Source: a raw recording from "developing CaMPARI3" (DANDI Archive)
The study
CaMPARI is a fluorescent calcium sensor that violet light converts permanently from green to red while calcium is high. It also dims reversibly on binding calcium, opposite in sign to GCaMP. The authors expressed CaMPARI1 and candidate variants in mice with viral vectors and compared them by two-photon imaging in living visual cortex.

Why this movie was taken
One of many such recordings. Living mouse phpV11-4 (P60, sex unknown) expresses CaMPARI1 variant 11 after retro-orbital injection of PHP.N-capsid virus. Imaged at 950 nm, 120 µm deep by the recording's name, during visual stimulation of unrecorded type and timing. Left: fluorescence; a calcium rise darkens a cell. Right: same area, fall below each pixel's 85th percentile in noise units (1 black, 11 white), so dimming appears white. The clip covers 59.6 s in 150 frames, 0.4 s apart, each averaging 12 raw frames (30 Hz), smoothed in time and space. It is a 172 x 172 px crop of 512 x 512, enlarged 2-fold; scale not recorded. Crop and excerpt were chosen using the authors' traces, not at random. Motion and bleaching are uncorrected; these, stray light, vessel shadows and noise mottle can also show on the right.

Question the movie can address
Does fluorescence change locally during the clip, where and when, and does any change look like a calcium signal or an artefact?

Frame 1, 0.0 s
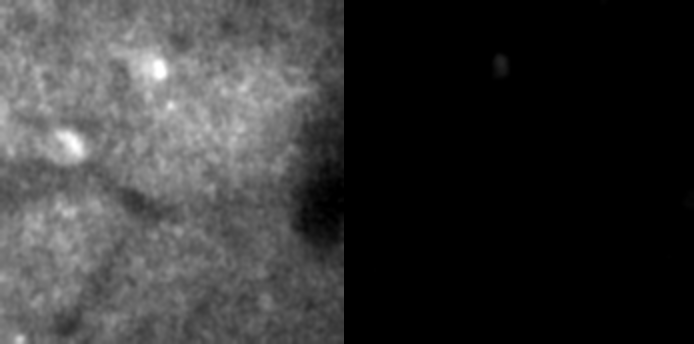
The tissue is layer 2/3 or nearby superficial visual cortex of a living mouse, where cell bodies sit in a dense neuropil of axons and dendrites fed by blood vessels. The virus has made cells express CaMPARI1 variant 11. When a neuron fires, voltage-gated channels admit calcium. The sensor's calmodulin domain binds it and the fluorescence drops, recovering as pumps and exchangers clear the calcium. Visual stimulation should drive only cells tuned to it, so a genuine response should be a dimming confined to one cell, lasting about as long as its calcium stays raised.

Two compact bright bodies, one in the upper part of the field and one nearer its left edge, stand out from the diffuse neuropil glow. They are probably strongly expressing cell bodies, though their type cannot be told here. The large dark area at one edge and the thin dark branching tracks are probably vessels, which lack sensor and block light.

Most of the tissue is near its bright, low-calcium reference. Only the upper cell shows a faint dimming, slightly to one side of its brightest part. This could be a small calcium elevation, perhaps fading or beginning, but a slight brain shift across a bright edge would look similar, and one frame cannot separate them.

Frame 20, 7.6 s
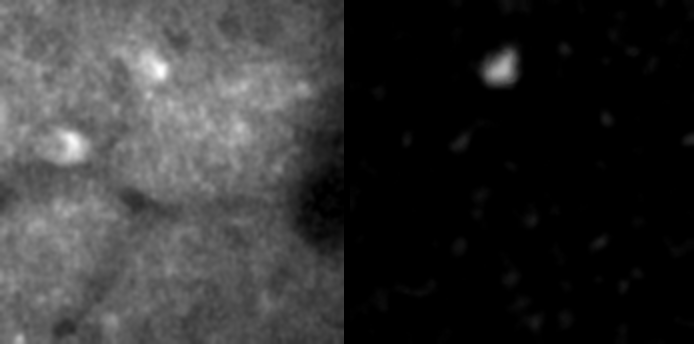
The upper cell probably had a calcium rise: its sensor began to dim after 1.6 s, across the whole body by 2.4 s, was darkest from 4.0 to 5.6 s, and had partly recovered by 7.6 s. A burst or sustained train of spikes would do this, with calcium entering faster than pumps and exchangers remove it. The slow recovery could reflect continued firing, slow clearance or slow release of calcium from the sensor; the movie cannot separate these, nor link the event to a stimulus.

The tissue as a whole also darkens by about 5% between 0.8 and 2.4 s, and the left-hand cell with it. The upper cell's first second of dimming is therefore partly shared. The rest is its own: against its surroundings it falls by about a further 7% from 1.2 to 4.0 s, while the left-hand cell does not. The shared fall could be a focus or excitation change, more absorption by blood, or weak activity in many axons and dendrites. A sideways brain shift fits poorly with dimming that fills the body, though a small focus change remains possible. A weak patch in nearby neuropil dims around 4.0 s and fades, too faint to call activity.

The faint signal at 0.0 s had nearly gone by 1.2 s, so it was not this event's onset. The field was brighter then, however, so an earlier elevation in this cell could be partly hidden.

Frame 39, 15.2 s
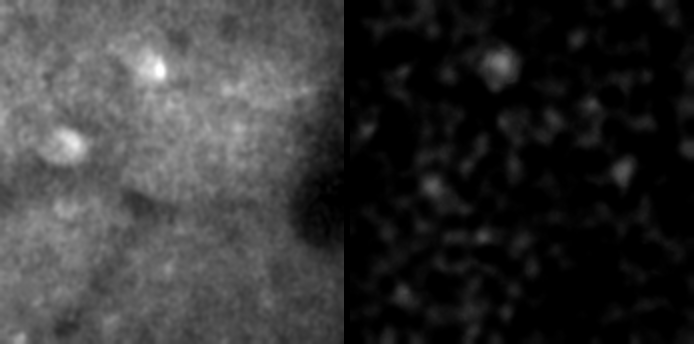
The upper cell cleared much of its calcium and then probably had a second, briefer rise. Its sensor recovered in steps: it stalled from 8.0 to 10.4 s and then brightened quickly, until only a trace of dimming remained at 11.2 to 12.0 s. This shows that the first change was reversible rather than bleaching or permanent photoconversion, although some calcium may remain. Dimming then returned across the same body by 12.8 s, was strongest near 14.0 s and had clearly weakened by 15.2 s. Renewed spiking would fit.

The second decline, about half done in little more than a second, is faster than the first. If both are calcium signals, slow release from the sensor alone cannot explain the long first recovery. Continued firing or slower clearance is more likely then, and the stall fits extra calcium entry.

Faint mottled dimming also spread through the neuropil at 8.8 s and from 12.8 s, with the field nearly clear at 11.2 s. The tissue and the left-hand cell both darken by 2 to 3% between 12 and 14 s, so the second event is partly shared. The upper cell nevertheless falls about 6% further than its surroundings, and the left-hand cell does not. The weak neuropil patches at 15.2 s are not convincing activity.

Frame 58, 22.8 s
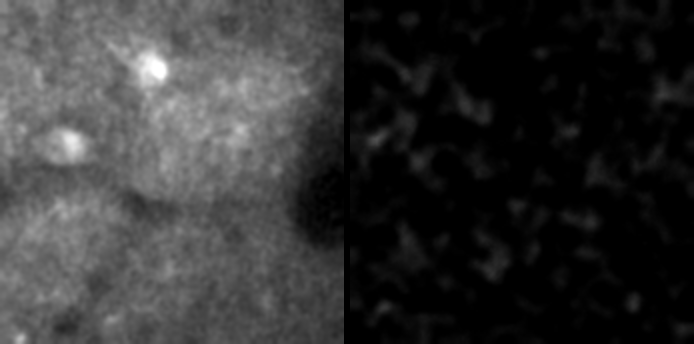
The upper cell has returned to a low-calcium state, more completely than before, and stays there. Pumps and exchangers have probably cleared the calcium from the second event, letting it leave the sensor. Only a small trace of dimming remains in the cell at 16.4 s and essentially none at 17.6 s, when its body is about 4% brighter against its surroundings than at 12.0 s. The cell had therefore probably not cleared all its calcium between the two events.

This recovery again argues against bleaching. It takes about three and a half seconds from the 14.0 s peak, which is compatible with the release rate of purified CaMPARI1, whose half-time works out at about 2.4 s (PMC6202339); the rate for variant 11 is not known here. The cell probably fires little, if at all, from then to 22.8 s.

A thin process leading away from the upper cell, probably a dendrite, is clearer at 21.6 and 22.8 s. Sensor recovery within it or a slight focus change could explain this.

Faint neuropil mottle comes and goes, notably at 19.2 and 22.8 s, but spares the upper cell body. The weak patches beside the left-hand cell do not fill it, so neither is convincing calcium activity.

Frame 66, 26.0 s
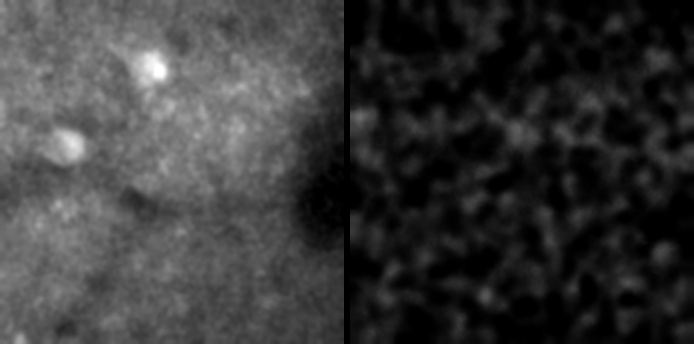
The upper cell stays in its low-calcium state, so it probably fires little, if at all, through 26.0 s. Its body stays as bright against its surroundings as in the preceding seconds, which extends its quiet period to more than eight seconds. The left-hand cell also lacks a response of its own.

The tissue as a whole changes more. Its fluorescence falls by about 2 to 3% between 23 and 26 s, seen as a network of weak patches that covers most of the field by 26.0 s. The upper cell is not spared: it loses about the same fraction, but it starts well above its reference, so the loss hardly shows as dimming. A shared brightness drop, a small focus shift or more absorption by blood could all do this, as could weak activity in many axons and dendrites. The thin vessel track leading to the large dark area looks sharper from 24.8 s, which would suit a focus or vascular change.

Within this fall, a patch of neuropil between the upper cell and the large vessel dims slightly more than its surroundings from 24.0 to 25.2 s and then recovers. At about 3% it is at the limit of the chance fluctuations elsewhere, so it is only a possible calcium rise.

A small round patch dims at 25.6 and 26.0 s, but it lies beside the large vessel's edge, where slight movement could produce it. I would not call it a cell response.

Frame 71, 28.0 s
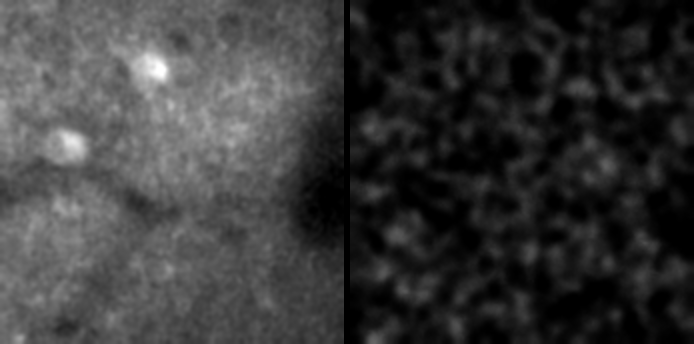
The upper cell remains in or near its low-calcium state, with no dimming of its own that fills the body, so its quiet period now exceeds ten seconds. The sensor gives no sign of a burst like the two earlier ones, although single spikes might be too weak to detect.

The left-hand cell shows a small dim spot at its lower edge from 26.8 to 27.6 s, nearly gone by 28.0 s. A brief local calcium rise is possible, but the rest of its body does not follow, so a slight brain shift across the bright edge is more likely.

The shared dimming does not reverse. The mottle eases a little by 27.2 s and returns at 28.0 s in different patches, but the tissue as a whole stays 3 to 4% below its level at 21 to 22 s. The individual patches are therefore mostly noise on a lasting fall. A small lasting focus shift, a change in blood absorption or a steady brightness drop would fit, and sustained weak activity in axons and dendrites is not excluded. Vessel tracks near the left-hand cell look clearer at 28.0 s while the upper cell's process looks fainter, again favouring a focus shift, though vessel widening could contribute. The round patch beside the large vessel disappears after 26.4 s, leaving no evidence of a cell response there.

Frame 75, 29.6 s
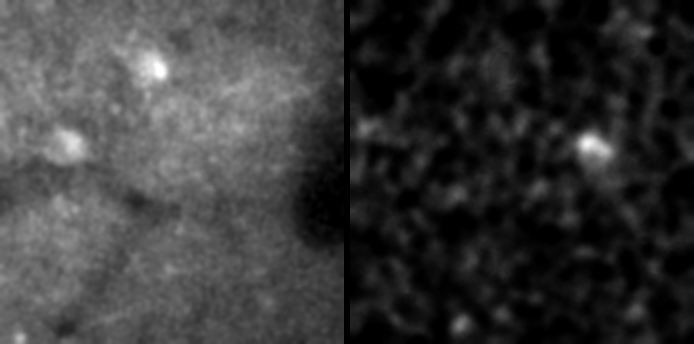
A structure in the neuropil between the upper cell and the large vessel probably begins a calcium rise, at about the place of the faint patch seen from 24.0 to 25.2 s. Its sensor dims as a short bar at 28.8 s, more strongly at 29.2 s, and most strongly at 29.6 s, when it has lost about 8% against its surroundings and the patch is roughly the size of the upper cell's body, with a faint tail on one side. Growth in one place over about a second fits calcium entering during firing faster than it is cleared. The source could be a weakly expressing cell body or a local dendrite, because no distinct bright body marks the spot.

The left-hand cell does not join in and the shared dimming of the field is steady meanwhile, so bleaching or a field-wide brightness drop is unlikely. A local focus or vascular change remains possible until recovery is seen.

The upper cell's body looks less bright at 29.6 s, with only a faint dimming, too weak to call a third event. A patch beside the branching vessel at 28.8 to 29.2 s fades by 29.6 s and is probably slight movement.

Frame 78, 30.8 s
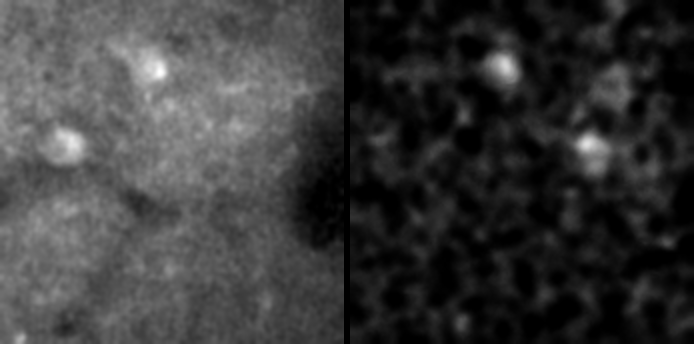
The upper cell probably begins a third calcium rise after its long quiet period. Its sensor dims faintly at 30.0 s, then clearly across the body at 30.4 and 30.8 s, again suggesting spiking that brings calcium in faster than it is cleared. The faint dimming I discounted at 29.6 s was probably its start.

The structure in the neuropil peaks earlier, around 30.0 to 30.4 s, and has weakened by 30.8 s. This first sign of recovery supports a calcium signal, as does its changing at a different time from the upper cell, which one focus shift would not easily explain. Its dimming now includes an adjoining lower lobe, so a weakly expressing cell body is plausible, though slight movement could alter its outline.

A fainter patch of about cell-body size appears nearby at 30.4 to 30.8 s; it needs to persist before I call it activity. The left-hand cell stays bright. Shared visual drive could recruit several cells, but stimulus timing is unknown.

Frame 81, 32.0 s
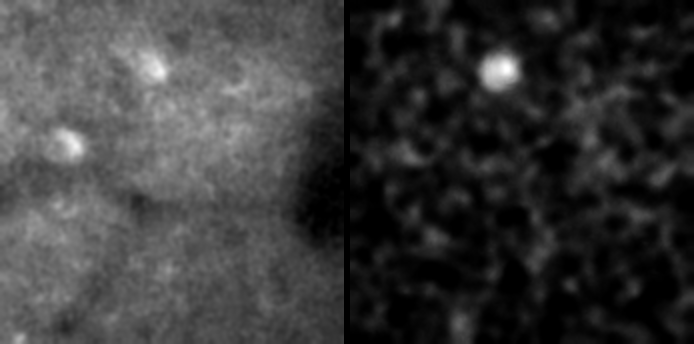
The upper cell's calcium keeps rising, or stays high, while the structure in the neuropil finishes its event. In the upper cell, the sensor's dimming strengthens until 31.6 s and fills the round body through 32.0 s, so calcium entry from continued spiking probably still matches or exceeds clearance.

The neuropil structure fades steadily: weaker at 31.2 s, a trace at 31.6 s and lost in the mottle by 32.0 s. Its whole event lasted about three seconds, and this reversal in place strengthens the case for a calcium signal cleared by pumps and exchangers. The thin vessel track sharpens by 32.0 s, suggesting a focus shift, but the recovery had already begun.

The fainter cell-sized patch persists at 31.2 s with a darker middle, then breaks up by 32.0 s. A weakly active cell with less sensor in its nucleus could look like this, but the signal is too weak to be sure. The left-hand cell still shows no body-filling response.

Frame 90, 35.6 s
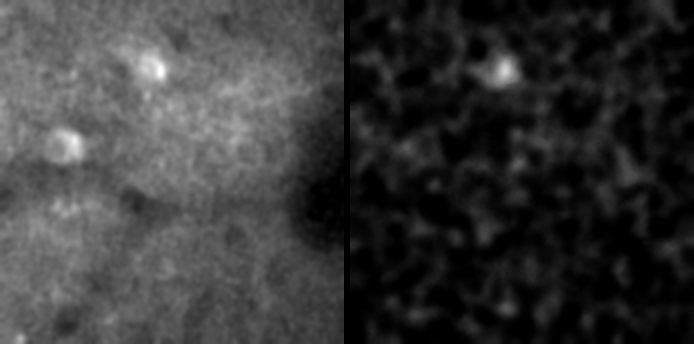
The upper cell is slowly coming out of its third calcium rise but has not reached its low-calcium state. Its sensor stays strongly dimmed through 33.2 s, so calcium entry probably still roughly balances clearance. Dimming weakens by 33.6 s, changes little until 35.2 s, then is smaller and fainter at 35.6 s. The event has already lasted more than five seconds, longer than the second and closer to the first. Because this cell cleared the second event faster, continued intermittent spiking probably prolongs this one, although slower clearance remains possible.

The dimmed area stretches slightly beyond one side of the body at 33.6 and 34.4 s, then rounds up again. Calcium in the base of a process could do this, but slight movement is as likely.

The neuropil structure shows no second event, and the weak cell-sized patch does not return. The left-hand cell has only faint dimming along its dimmer side around 32.8 to 33.2 s, no stronger than the mottle.

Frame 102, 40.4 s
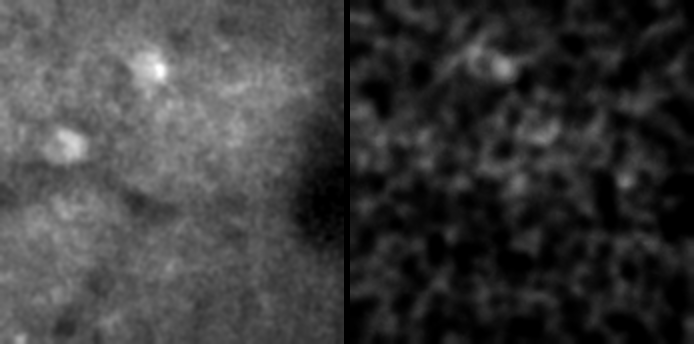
The upper cell is still clearing its third calcium rise, slowly and unevenly, and has not reached its low-calcium state by 40.4 s. Its sensor's dimming shrinks at 36.4 s, fills more of the body again at 37.2 s, then weakens through 39.6 s, leaving a fainter remnant. A few extra spikes could explain the brief rebound, but it is barely larger than the frame-to-frame flicker. The event now exceeds ten seconds, so calcium probably keeps entering at a low rate, although slower clearance or a slight lasting focus change could contribute.

At 40.4 s, dimming also appears along the upper cell's process as a streak and small loop. The process has lost about 7% against its surroundings in little more than a second, more than comparable patches of neuropil change over the same moments, so it is unlikely to be noise alone. Calcium entering the dendrite is possible. However, the cell body does not dim with it, the process looks blurred and neuropil mottle strengthens at the same moment, so a focus shift that moves the thin process out of the imaged plane remains a strong alternative.

The left-hand cell dims only along its margin from 38.0 to 39.6 s, without filling its body, which fits slight brain movement better than firing.

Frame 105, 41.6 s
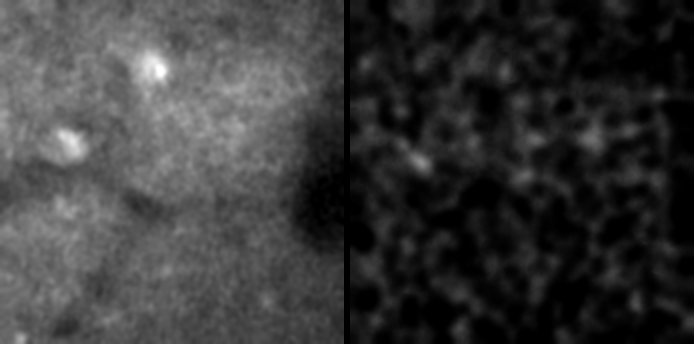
The upper cell has cleared most of its third calcium rise, but not all of it. Its sensor still shows compact dimming at 40.8 s, which shrinks by 41.2 s to a faint trace at 41.6 s. Allowing for the shared darkening of the field, the body is still about 3 to 4% dimmer than in its quiet period before this event. Pumps and exchangers have probably nearly caught up, while a little calcium remains or continues to enter. The final step is quick and coincides with changes around the cell, so a focus shift may have contributed.

The process stays dim at 40.8 s, when the streak is lost and the loop becomes a patch beside the body, and it has largely recovered by 41.6 s. A dimming of under two seconds in the process could be a brief dendritic calcium rise. Its changing shape, and the return of the process to sharpness as it fades, fit a focus shift at least as well.

The left-hand cell dims in a small spot at its lower edge from 41.2 to 41.6 s, much as around 27 s. Its outline also changes and the rest of its body stays bright, so slight movement remains more likely than firing. A crescent of dimming in the neuropil below the upper cell breaks up by 41.6 s; it is too weak to call a cell response.

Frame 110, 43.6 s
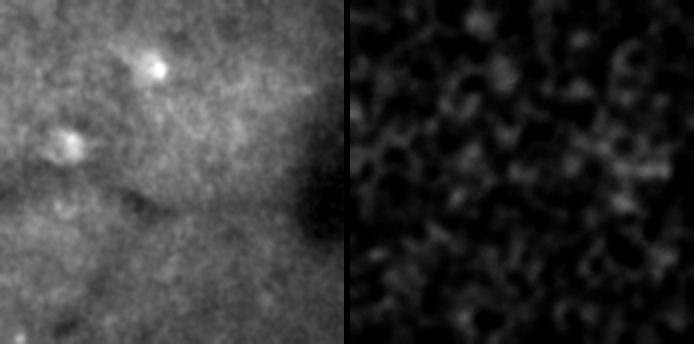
The upper cell probably keeps a small calcium elevation after the third event. The dimming has no clear shape beyond a small spot at one edge of the body at 42.0 s, which weakens by 42.4 s. Yet against its surroundings the body as a whole stays about 3 to 4% dimmer than in its quiet period at 18 to 26 s, a larger lasting change than in other patches of tissue. Low-rate firing or slow clearance would do this, as could a small lasting focus shift. A faint dimming then takes roughly the shape of the body at 43.2 and 43.6 s, but it is no stronger than the surrounding mottle, so I would not call it a fourth event.

The left-hand cell shows no such lasting change, and its lower-edge spot fades by 42.8 s without spreading through the body. A weak loop of dimming then passes around and beside the cell at 42.8 to 43.2 s and breaks up. Meanwhile, the upper cell's process and the thin vessel track look sharper, so a small focus shift is more likely than firing there. A streak beside the large vessel's edge at 43.2 to 43.6 s probably has the same cause.

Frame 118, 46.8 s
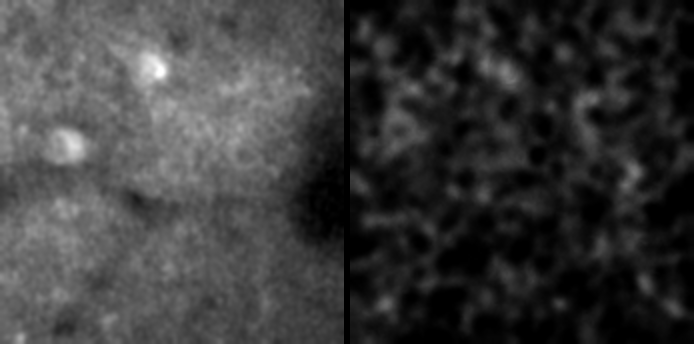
The upper cell holds its small remaining calcium elevation until about 46.4 s, so the faint dimming at 43.2 to 43.6 s did not become a fourth event. The sensor's dimming there breaks up by 44.8 s, but the body does not regain the brightness of its quiet period. At 46.8 s dimming returns as a slightly stronger two-lobed patch over the body and the base of its process, with the body losing about 2% against its surroundings in under a second. Renewed calcium entry is possible, but the process sharpens in the same frame and mottle rises nearby, so it must persist or fill the body before I call it an event.

The left-hand cell shows its closest approach yet to a body-wide dimming, at 45.2 s, though this is very faint and strongest on its dimmer side. It does not grow as earlier responses did. By 46.8 s the dimming is instead a weak ring mostly beside the cell, whose outline has also become rounder. A small focus or position shift explains this better than firing.

The neuropil patches change place without any clear rise and recovery, so they give no convincing calcium signal.

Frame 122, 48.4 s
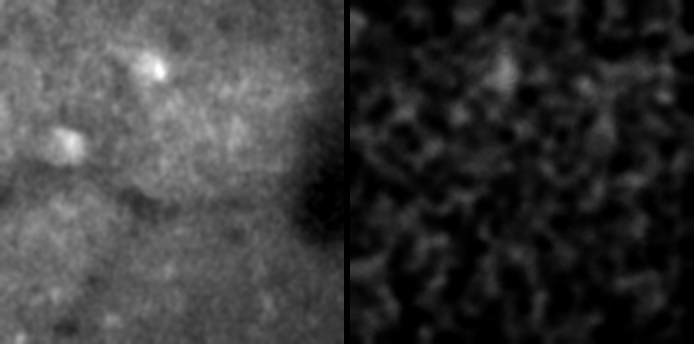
The upper cell may have a small, sustained calcium elevation, but it is not yet a convincing fourth event. Its sensor's two-lobed dimming merges into one oval over the body and process base at 47.2 s, becomes broader and fainter through 48.0 s, then tightens over part of the body at 48.4 s. This persistence makes noise alone less likely, and low-rate firing could keep calcium slightly raised. However, the dimming does not build as in the earlier events and keeps changing outline, so a small lasting focus shift fits about as well.

The left-hand cell still shows no body-filling response. The ring beside it breaks up after 47.2 s, and the cell stays bright, which supports movement at its edges. A patch beside the large vessel also fades by 48.4 s.

In the neuropil between the upper cell and that vessel, a faint teardrop of dimming emerges at 48.0 to 48.4 s, roughly where the earlier structure responded. Renewed calcium entry there is a guess until it strengthens.

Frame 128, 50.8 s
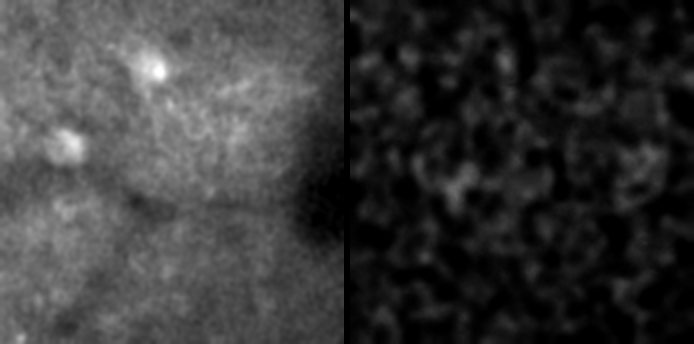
The upper cell's latest dimming fades without becoming a fourth event. It is briefly stronger at 48.8 s, but narrows to a strip along one side of the body by 49.6 s and leaves only a faint spot by 50.8 s. The body is then about as bright against its surroundings as at 46.0 s, so the extra calcium has probably gone while the small elevation left after the third event may remain. A few spikes followed by clearance could do this. However, the earlier events filled the body, so a slight movement or focus shift is at least as likely.

The neuropil teardrop spreads into a diffuse patch at 49.2 to 50.0 s, then breaks up by 50.8 s. It remains much weaker than the response near 29.6 s and never forms a compact body, so renewed calcium entry there is unsupported.

The left-hand cell stays bright, with no body-filling dimming. Fine strands below the upper cell look sharper by 50.8 s, while new weak patches appear beside the branching and large vessels, which favours a small focus or position shift over new firing.

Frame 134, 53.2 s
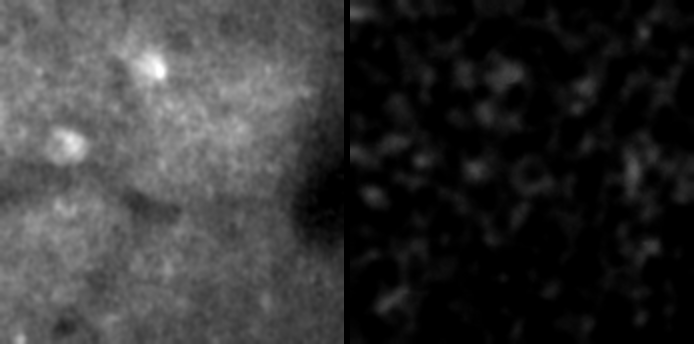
The upper cell may have another small, brief calcium rise, similar in size to the dimming that began at 46.8 s and much weaker than its three clear events. Its sensor's dimming spreads from a narrow spot at 50.8 to 51.2 s into a compact patch over the body by 52.0 s. It holds through 52.4 s, then weakens to a trace by 53.2 s. A few spikes followed by clearance would fit. The body loses only 2 to 3% against its surroundings, however, which ordinary patches of neuropil occasionally do too.

The field as a whole brightens slightly while this patch lasts, so a field-wide brightness drop is unlikely. However, the dark gap along the branching vessel and a small dark spot far below the left-hand cell become clearer by 52.8 s. A focus shift or vascular change therefore remains a real alternative.

The left-hand cell stays bright without a body-filling dimming. Neuropil patches below the upper cell and toward the large vessel change shape and fade, forming no sustained cell-like response.

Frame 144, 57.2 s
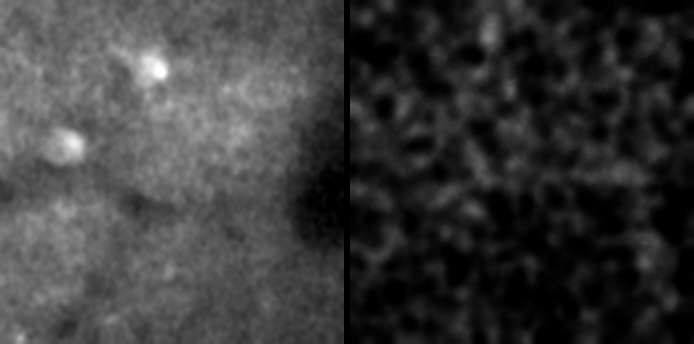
The upper cell probably clears the small elevation that had lasted since its third event and returns to its low-calcium state. Its sensor leaves only a streak at the body's lower margin at 54.0 s, which is essentially gone by 55.2 s. At 55.2 to 56.0 s the body is, for the first time since 29 s, about as bright against its surroundings as in its quiet period. The left-hand cell changes less, so part of this recovery belongs to the upper cell. Calcium clearance after firing stops would fit, but a focus shift is not excluded, since the cell's process sharpens as the dimming disappears.

The neuropil is close to reference at 55.2 to 56.0 s, then the tissue darkens by about 3% across most of the field by 57.2 s. The bright cells are not spared: the left-hand cell loses about the same fraction and the upper cell about 5%, although no compact patch fills either body. Shared activity in axons and dendrites is possible, but the brightest patch, just above the upper cell, has no visible body, and a faint band lies beside the thin vessel track. A focus, brightness or vascular change is more likely.

A narrow spot between the upper cell and large vessel at 54.0 to 54.4 s vanishes without becoming cell-like.

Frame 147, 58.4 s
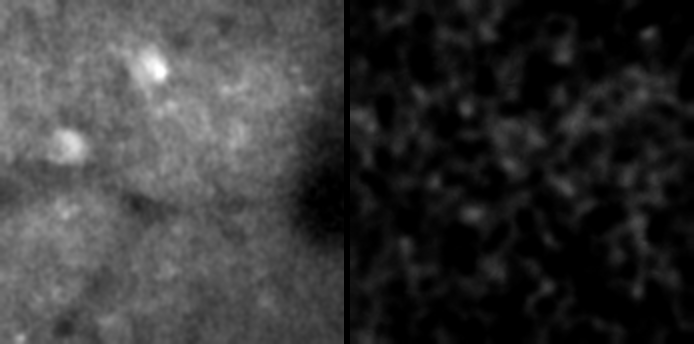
The upper cell stays near its low-calcium state, so it probably fires little through 58.4 s. Its body darkens and begins to recover with the rest of the tissue, and a small spot at its lower edge fades after 57.6 s. It is still about 2% dimmer against its surroundings than at 55.2 to 56.0 s. A slight calcium elevation is possible, but the change is barely beyond what other patches show. The left-hand cell shows no response of its own, and its outline becomes rounder, as it did during earlier probable shifts.

The widespread dimming eases within about a second, leaving much of the field closer to reference by 58.4 s. Brief shared activity in axons and dendrites could recover this way. However, the upper cell's process becomes fainter while small bright points below it sharpen, so a focus shift is the likelier cause. The patch just above the upper cell lengthens at 57.6 s, then is nearly gone by 58.4 s without revealing a cell body.

A diffuse patch between the upper cell and the branching vessel loosens into a faint ring by 58.4 s. A weak cell with little sensor in its nucleus is only a guess, because the patch never strengthens above the mottle.

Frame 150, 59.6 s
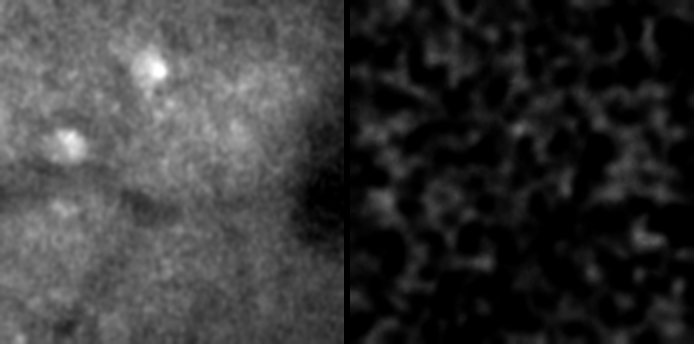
The upper cell ends the clip near its low-calcium state, so it probably fires little through 59.6 s. Its body stays bright with no filling dimming, although against its surroundings it has not regained the level of 55.2 to 56.0 s. The left-hand cell also stays bright; only a faint strip crosses it, so the clip ends without a convincing response there.

The spot of the earlier neuropil structure brightens by about 6% against its surroundings from 58.4 to 59.6 s. This is opposite to a calcium rise. It could be calcium falling below its usual level there, but a slight movement or focus change is more likely.

The ring between the upper cell and the branching vessel is clearest at 58.8 s and breaks up by 59.2 s, so the weak cell I guessed at gains no support. A new faint ring below the left-hand cell is no stronger than the mottle. A patch beside the large vessel becomes hook-shaped by 59.2 s and persists, while the dark gap along the branching vessel broadens, which suggests a focus or vascular change. The neuropil mottle rises at 59.6 s as the image turns grainier, probably because smoothing has fewer frames at the clip's end.

Across the clip, the upper cell's three reversible events and the neuropil structure's response near 29.6 s remain the best calcium signals.

